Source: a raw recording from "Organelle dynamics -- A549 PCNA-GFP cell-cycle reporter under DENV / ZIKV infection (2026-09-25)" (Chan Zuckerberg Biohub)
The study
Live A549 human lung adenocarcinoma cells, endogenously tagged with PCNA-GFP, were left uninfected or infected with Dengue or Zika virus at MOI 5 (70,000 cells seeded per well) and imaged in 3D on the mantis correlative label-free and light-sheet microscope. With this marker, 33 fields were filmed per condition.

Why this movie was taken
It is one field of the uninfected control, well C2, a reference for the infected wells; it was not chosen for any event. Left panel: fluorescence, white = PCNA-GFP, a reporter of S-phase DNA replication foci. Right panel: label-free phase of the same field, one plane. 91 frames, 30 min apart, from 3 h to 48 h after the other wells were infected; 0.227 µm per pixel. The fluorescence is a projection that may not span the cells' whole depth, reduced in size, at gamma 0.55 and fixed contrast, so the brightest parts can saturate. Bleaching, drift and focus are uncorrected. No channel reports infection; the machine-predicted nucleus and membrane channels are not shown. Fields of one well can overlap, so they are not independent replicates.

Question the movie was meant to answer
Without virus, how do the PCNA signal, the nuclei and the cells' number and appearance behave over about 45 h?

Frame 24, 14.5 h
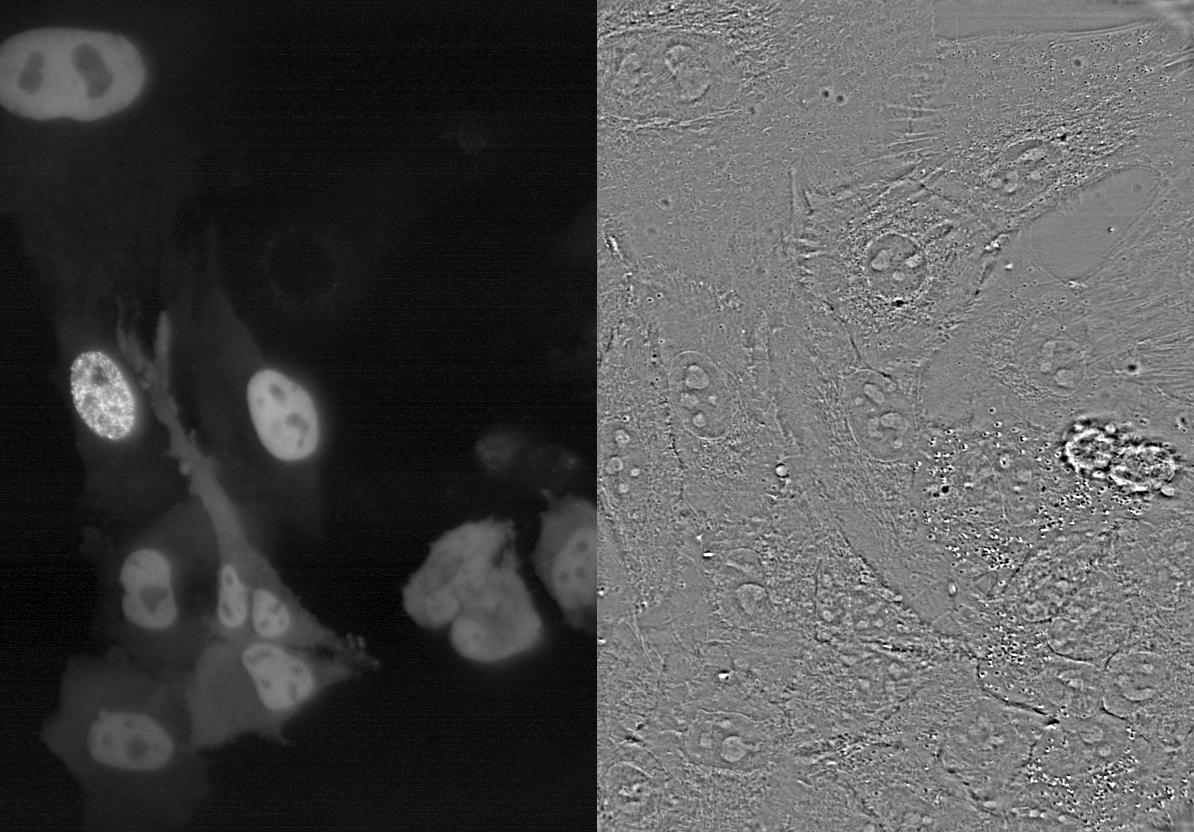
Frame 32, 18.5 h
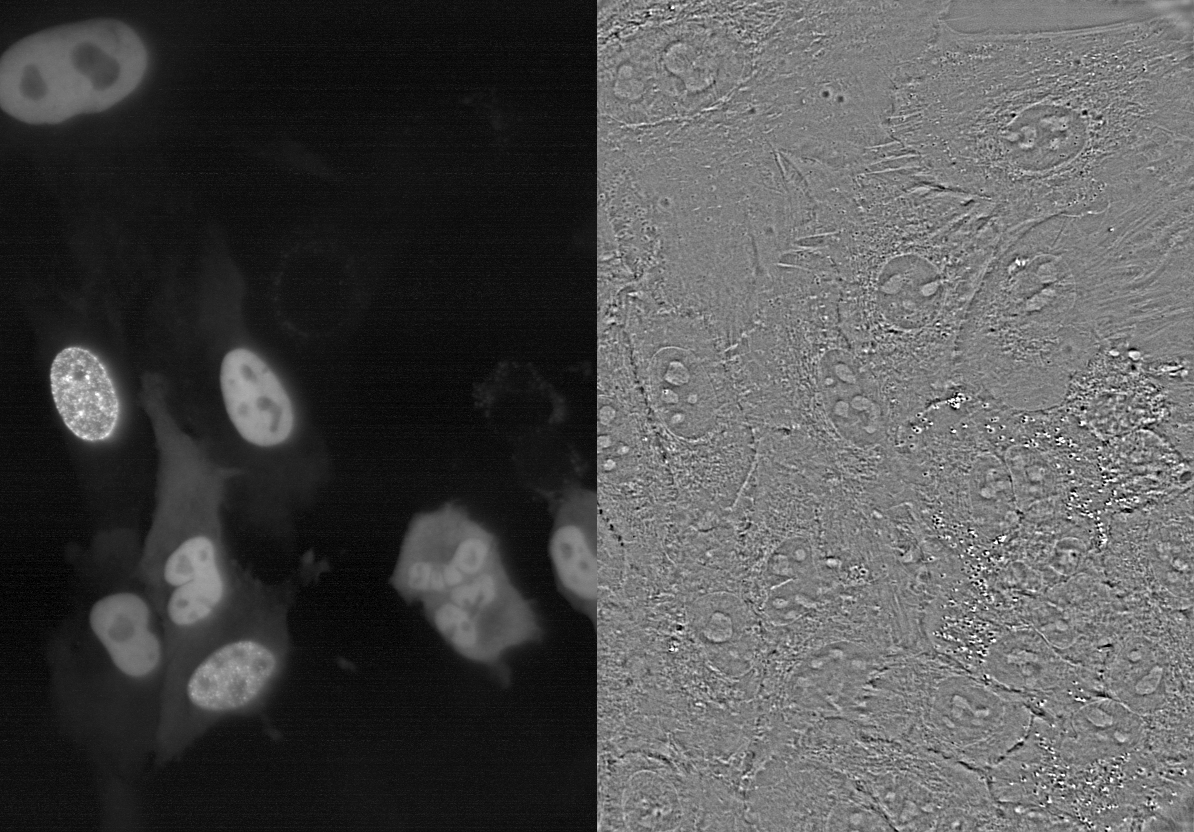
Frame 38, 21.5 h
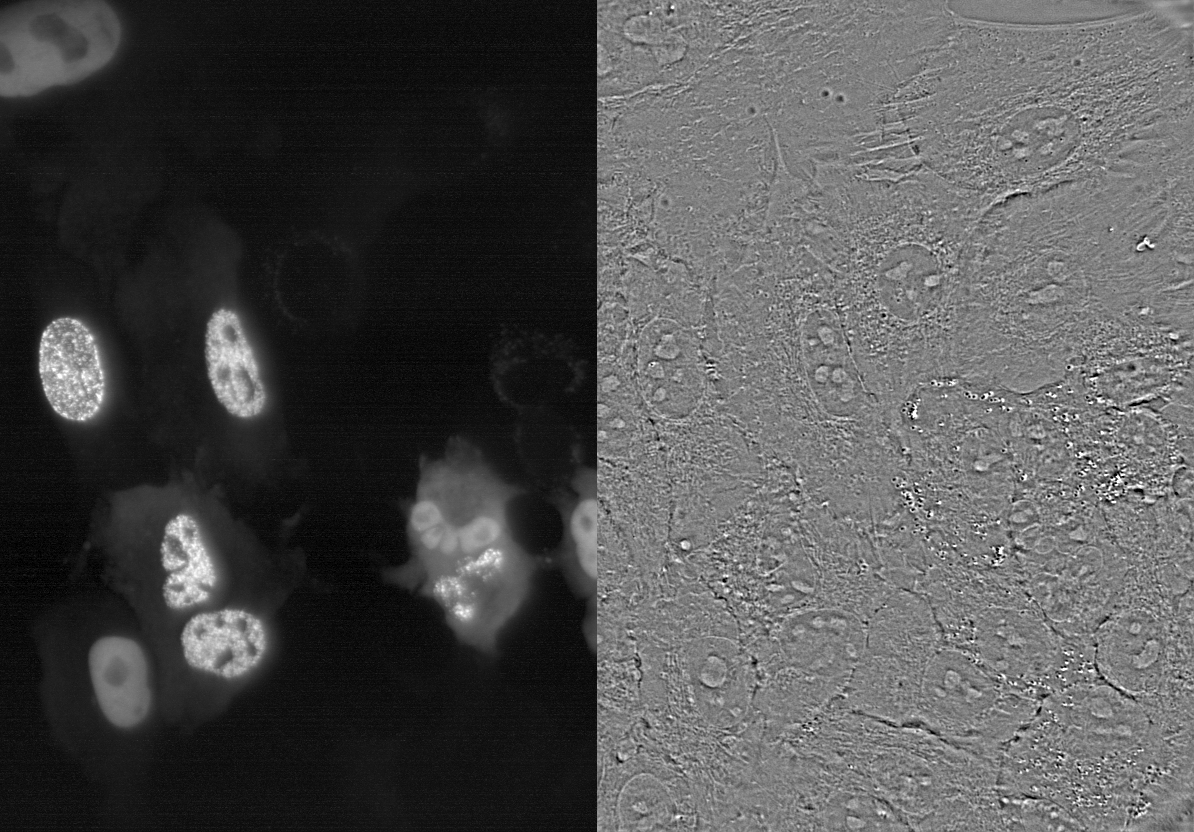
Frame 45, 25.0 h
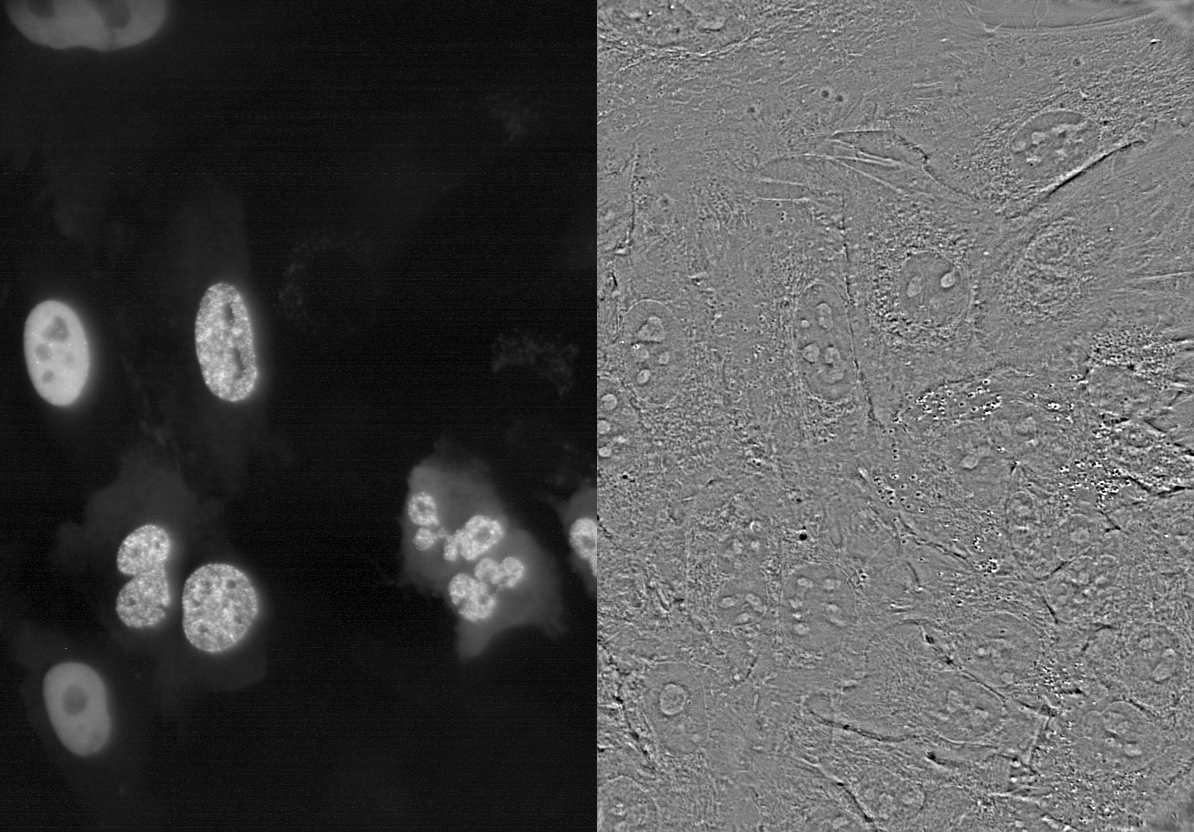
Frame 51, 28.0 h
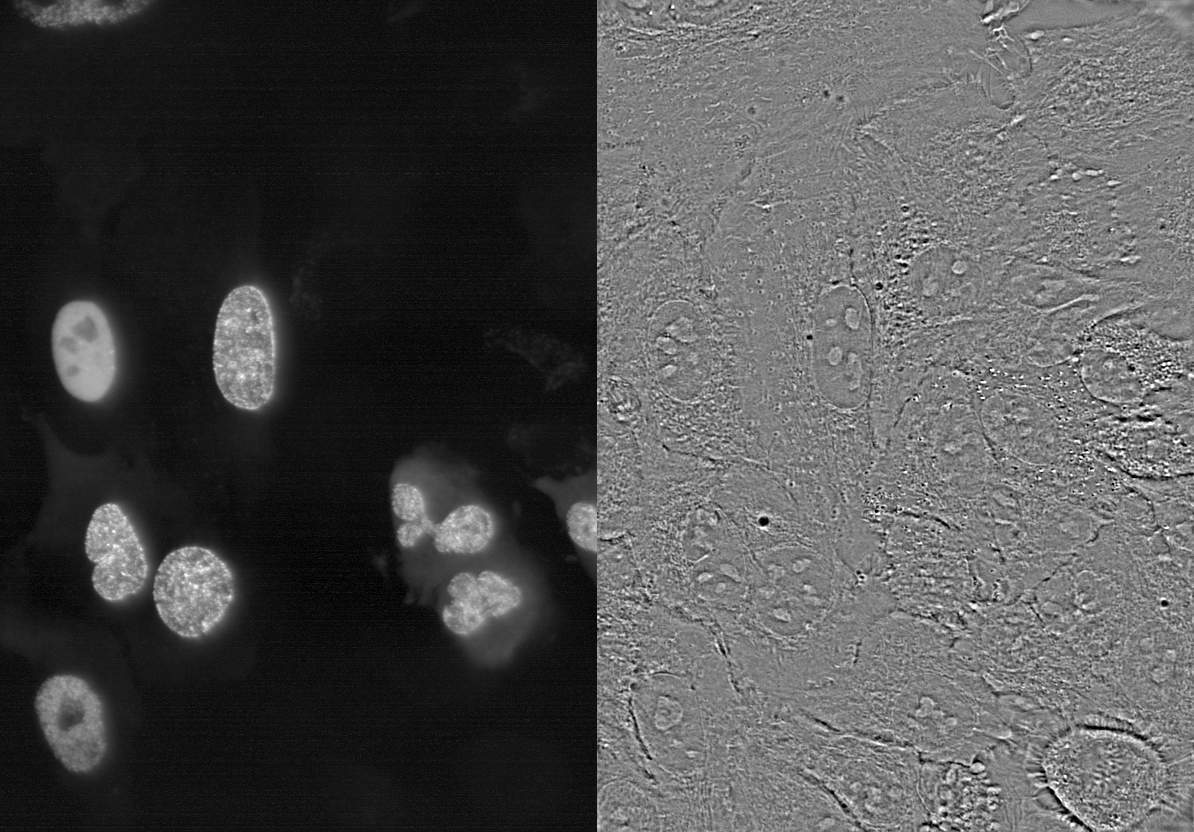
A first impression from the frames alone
Nuclear import fault recovers during each cycle and returns after mitosis in both sisters. Seen: after the 13.0 to 13.5 h division both daughters kept much PCNA in the cytoplasm, yet started S phase at 21.5 to 22.0 h; nuclear contrast improved until bright smooth lobes stood out at 38.5 to 39.0 h. After the second mitosis at about 40 h all the progeny spread flat by 41.5 h with almost undifferentiated PCNA, and nuclei emerged only slowly to 48.0 h. The second delay looks worse than the first. Established: nuclear reassembly needs membrane sealing, lamina and pores. Inference: a cell-inherited fault (tetraploidy, multipolar spindle, envelope or lamin defect) resets at every mitosis, and re-spreading is uncoupled from import. Replication starting while import looks incomplete is also notable.

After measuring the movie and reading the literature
Slow return of PCNA to nuclei after division
In one family of uninfected lung cancer cells, all three filmed divisions were followed by hours in which the replication protein PCNA barely stood out in the new nuclei, although part of this may be an effect of thick, poorly spread cells on a projected image.

The tests that would show slow import - raw 3D nuclear concentration, and DNA, envelope and second-cargo markers - could not be run. What follows is about projected PCNA contrast.

PCNA leaves the nucleus at envelope breakdown and is re-imported when the envelope reforms. In comparison cells of this uninfected film nuclei stand out within one or two frames, and 2 h after division N/C is mostly 1.9 to 6.9, with one daughter at 1.6. In the reported lineage, 3 of 3 mitoses were followed by near-uniform cells. After the first (frames 20-22) N/C was 1.1 and 1.6 at about 2 h; linked lobes then emerged over 5-7 h, and by G2 both sisters had N/C of 5-15. Both formed metaphase plates in the same frame, divided, spread, and three measured progeny had N/C of 1.0-1.3. By 48 h these were 5.9, 2.2 and 0.9. The claim that the second delay is worse is weak, and contrast had risen substantially before replication foci.

A similar state occurs in 2 of 4 other uninfected fields, all one well. In 0384 the mother's daughters stayed uniform for hours, formed lobed nuclei and recovered; at the next mitosis one sister's progeny were slow again, but the other's were not (2.4-2.5). In 0027 several cells were slow, mostly without lobes. Fields 0138 and 0235 showed none in the divisions checked. This speaks against a simple inherited fault, and lobing is neither necessary nor sufficient.

Could projection produce it? Partly, perhaps largely. N/C at 2 h follows footprint (rho 0.82, 16 divisions, related cells included, post hoc), much of the recovery accompanies spreading, and pooled lineage signal drops and recovers around mitosis (2016, 1459, 2007), so the projection is not conserving signal. Against a purely optical cause: contrast rose from 1.55 to 2.36 at unchanged footprint (frames 84-91), equal-footprint cousins in 0384 differ, and some 0027 nuclei look darker than their cytoplasm. PCNA amount does not explain it (rho 0.02). Mitotic arrest is unlikely, since the daughters are flat without condensed chromosomes.

I judge real, graded slow re-accumulation in compact daughters somewhat likelier than optics alone. The cause is untested.

The nearest paper I opened, PMC5464964, reports low nuclear PCNA for 8-10 h after mitosis; PMC7289584 reviews delayed reassembly on mis-segregated chromatin. What remains as new is the near-loss of nuclear contrast for hours and its return in one lineage. The search was limited.

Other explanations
1. Optical: thick compact cells overlay bright cytoplasm on normal nuclei (about 35% as main cause). For: footprint correlation, non-conserved signal, unknown projection depth. Against: f84-91 recovery at constant footprint, equal-footprint cousins, dark nuclei. Not excluded.
2. Heritable envelope/lamina or segregation fault (about 10%). For: 3 of 3 lineage mitoses, lobed nuclei. Against: sister L in 0384 recovered normally; the 0384 mother began with one oval, strongly labelled nucleus; 0027 cells mostly unlobed; a main-film cell (B) with a lobed daughter had visible nuclei by f22-23.
3. Prolonged mitosis (under 3%). Against: plates at f75, four flat progeny at f76-77, no dark chromosome mass later.
4. Larger PCNA-GFP load (about 2%). Against: rho 0.02 with G2 total; hand-seeded totals, and doubtful discs T and M are included.
5. Saturation, bleaching or focus: peak grey in the lineage box 119-152 at f25, f79, f85, f91; neighbours have clear nuclei in the same frames. A different focal depth of compact cells is not excluded.

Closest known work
Nearest opened: PMC5464964 (passages), endogenous mRuby-PCNA: redistribution to cytoplasm at envelope breakdown, nuclear level low for 8-10 h after mitosis, then rising. Slow nuclear PCNA rise is therefore partly known; left as new is only the near-uniform nucleus/cytoplasm for hours in some daughters and its return at the next mitosis in one lineage.
PMC7289584 (opened, passages): review of delayed envelope/pore assembly on mis-segregated or inner-core chromatin; possible mechanism, not this phenomenon.
Abstracts only, not opened: PMC11379398 (induced reassembly defects, Drosophila), PMC8605325 and PMC6505630 (micronuclei), PMC7614780 (nuclear force alters transport), PMC11423809 (transport responds to force, not density, in monolayers), PMC9849139 (pore assembly after mitosis).

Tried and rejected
Automated round-cell detection missed most divisions, so they were listed by eye. The first disc run had cytoplasm discs outside cells (A gave a nonsense ratio) and a merged G2 mask for C; several discs were moved and C's total dropped after seeing results. The idea that brighter mothers import slower failed (rho 0.02). A claim in my first draft, that 0384 repeats the delay in its next generation, was narrowed: only one of two sisters did; its pooled 1.76 at f80 mixes the other sister, just divided. The right-edge neighbour in the main film also looks uniform after f76, but its nucleus may lie outside the field; not counted. Not computed: p90/p25 in ordinary cells, footprint correlation without related cells.

